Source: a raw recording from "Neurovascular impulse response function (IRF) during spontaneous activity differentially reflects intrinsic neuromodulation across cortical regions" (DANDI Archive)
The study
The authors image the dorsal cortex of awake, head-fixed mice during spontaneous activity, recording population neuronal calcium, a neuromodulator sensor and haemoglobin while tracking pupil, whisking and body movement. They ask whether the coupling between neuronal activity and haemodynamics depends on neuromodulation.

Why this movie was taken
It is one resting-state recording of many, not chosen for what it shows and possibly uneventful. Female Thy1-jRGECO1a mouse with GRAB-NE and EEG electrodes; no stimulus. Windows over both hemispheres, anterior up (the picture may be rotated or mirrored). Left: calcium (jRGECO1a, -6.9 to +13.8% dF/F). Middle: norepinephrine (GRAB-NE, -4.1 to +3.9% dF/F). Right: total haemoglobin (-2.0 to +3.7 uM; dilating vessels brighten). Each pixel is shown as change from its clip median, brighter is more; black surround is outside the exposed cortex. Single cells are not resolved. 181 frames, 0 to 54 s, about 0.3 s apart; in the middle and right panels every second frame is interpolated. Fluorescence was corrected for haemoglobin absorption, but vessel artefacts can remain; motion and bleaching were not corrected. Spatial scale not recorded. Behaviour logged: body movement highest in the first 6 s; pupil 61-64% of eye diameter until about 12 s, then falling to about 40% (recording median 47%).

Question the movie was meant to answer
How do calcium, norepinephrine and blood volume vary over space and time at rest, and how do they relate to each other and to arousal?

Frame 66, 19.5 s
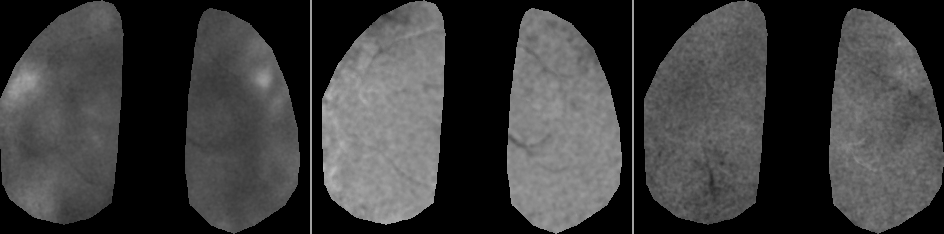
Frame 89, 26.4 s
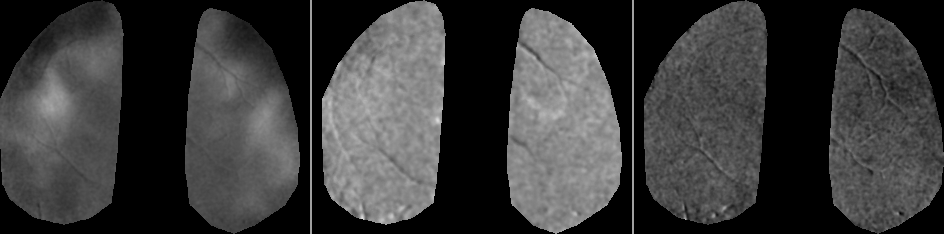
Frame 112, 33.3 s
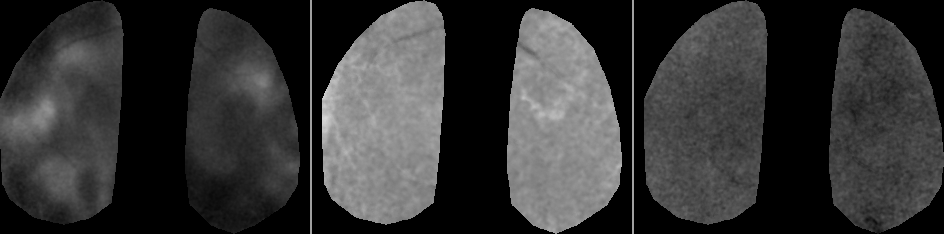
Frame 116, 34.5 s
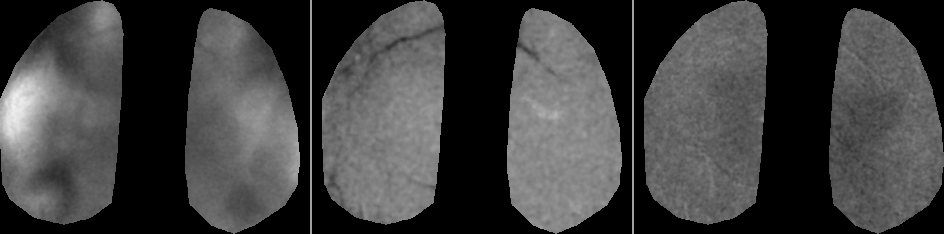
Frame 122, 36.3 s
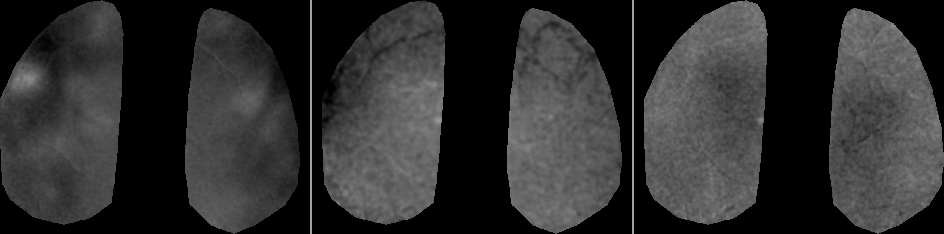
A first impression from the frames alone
A small anterior calcium focus fires again and again at the same site and may lead larger lateral bursts. Seen: a compact calcium focus appears at what looks like the same place at 16.8, 18.3, 19.5, 19.8, 24.6, 44.7, 45.0, 46.2 and 50.7 s, while activity around it changes freely. A roughly mirrored anterior focus accompanies it at 16.8, 18.3 and 44.7-46.2 s. The notes treat such foci as separate events and do not mention the fixed site. Timing: by the notes, larger lateral or anterolateral bursts follow at 17.4, 45.0 and 51.0-51.3 s, within about 0.3-0.6 s, though not always on the same side. After 24.6 s no clear burst follows in the sampled frames. Inference: this could be a small orofacial or whisker motor zone driven by face movement, a hub that seeds quiet-state bursts, or a focally hyperexcitable site (for example injury near a window or electrode). A fixed optical blemish is less likely because it switches on and off within frames.

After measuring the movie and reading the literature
Paired anterior cortex spots flicker in resting mice
In two recordings of one resting mouse, a roughly half-millimetre spot of anterior-lateral cortex lights up repeatedly at one fixed place, often but not always with its mirror twin in the other hemisphere; this looks like an ordinary small motor or sensory area, and there is no reliable sign that it triggers larger bursts.

What fails comes first. The idea that this small spot leads larger lateral bursts is not supported. One early test was positive, but only 5 of 36 overlapping definitions reach p<0.05 uncorrected. Comparing lateral calcium after and before events gives -1.1 in the main movie, 1.6 in the second session, 2.35 and 0.5 in two other mice, combined z=1.6. A weak effect is not excluded.

What stands is the fixed site. At 9 of 9 cited frames the right spot is above its surround. Its events scatter by 1.55 pixels; random sites scatter by a median of 7.4. When hot spots are chosen in the first half of the clip and tested in the second, the right spot and its left counterpart are the two tightest of 14, in both sessions of this mouse. They are not unique: one medial posterior site in the main movie is nearly as fixed.

The left spot is correlated with the right at zero lag, r=0.79 and 0.88 in the two sessions, beyond any time shift. It does not join every event. It is at background at 3 of 9 cited frames, and 8 of 16 and 12 of 15 right events are matched within 0.3 s, against at most 5 and 8 by shifting. Many other sites in the cortex are as well matched between hemispheres.

Could processing have made it? Local filtering and median subtraction sharpen spots, but the spots are visible in unfiltered frames, and the positions hold across halves and sessions. Frame shifts are near zero. GRAB and haemoglobin show no focal peak there, though GRAB correlates modestly with one focus in the second session. Calcium uses every third frame, so shorter lags are invisible. Fifty-four seconds per recording limits all timing tests.

Two of three one-window mice have a similar anterolateral focus, matched only by eye; the third was rejected. Bilateral pairing itself is counted in one mouse only.

The best explanation, inferred, is a normal paired functional field. With a borrowed scale it lies about 2.65 mm from the midline, at or just outside the published tongue-jaw motor range. Forelimb or mouth sensory cortex remains possible. Cause is untested: no face video or EEG was available, and the relation to body movement is negative in one movie but not in the other three.

Nearest known work is PMC6859494, with mirrored resting activity in PMC6510533. The source paper could not be read. I score this as an ordinary new case of a known kind.

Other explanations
1. Hub that seeds lateral bursts: about 7%. For: one first test gave 40-42% of events followed by a burst against 21-23% by chance, p 0.01-0.02; second session left side, up to p<0.01 in one definition; Thy1_302 after-minus-before z 2.35, p 0.006. Against: 5 of 36 overlapping definitions reach p<0.05 uncorrected; main movie z -1.1, second session 1.6, Thy1_306 0.5; combined z 1.6 over 4 movies, 1.7 for the whole posterior cortex.
2. Focal hyperexcitability or injury: about 5%. For: compact, brief, one side can fire without the other. Against: paired in 2 of 2 bilateral recordings, similar focus in 2 mice with cannulas and no EEG electrodes. EEG not examined, so not excluded.
3. Optical, vessel or motion artefact: about 3%. For: the foci lie near the lateral ends of anterior vessels. In the second session the right focus correlates 0.32-0.36 with GRAB. Against: round blobs, negligible shift, no focal variability peak in GRAB or HbT. Raw reflectance was not available.
4. Forelimb or mouth sensory field instead of tongue-jaw motor: about 30-35%; same class as the best explanation.
5. Uneven indicator expression: may inflate amplitude; untestable here.

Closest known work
Nearest: PMC6859494 (opened), tongue-jaw M1 as a compact frontal field, 2.1-2.6 mm lateral, by stimulation, widefield calcium and tracing. Same: probable place, compact spot. Differs: evoked, anaesthetised for the widefield part, one hemisphere. Left as new: only that a similarly placed pair fires spontaneously in awake rest.
PMC6510533 (opened): ongoing activity is largely bilateral, citing mirrored activity in awake mice. Same: mirror symmetry at rest. Differs: the passages read do not single out this spot.
PMC8285666 (opened): tongue-jaw M1 and ALM as separable widefield nodes; task.
PMC7179949 (opened): localised widefield components, mouth S1 and secondary motor, consistent across sessions; task and method.
PMC10255067 (opened): mouth field active in spontaneous licking; electrophysiology.
PMC11177117 (opened): similar instrument, 20 um pixels; no such focus in the passages read.
PMC6181368 (opened): expression reproducible within a Thy1-jRGECO1a line; no focal spot mentioned in the passages read.

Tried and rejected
Motion and vessel/GRAB crosstalk. Focus as the only fixed site: rejected, (159,221) is nearly as fixed. Focus as specially bilateral: rejected. Left partner always present: rejected; my earlier statement that the reader was wrong here is withdrawn. Quieter during movement as a general rule: rejected, 1 of 4 movies. Whisking drive at 2-s resolution. Leading lateral bursts. Thy1_301 as a replicate.

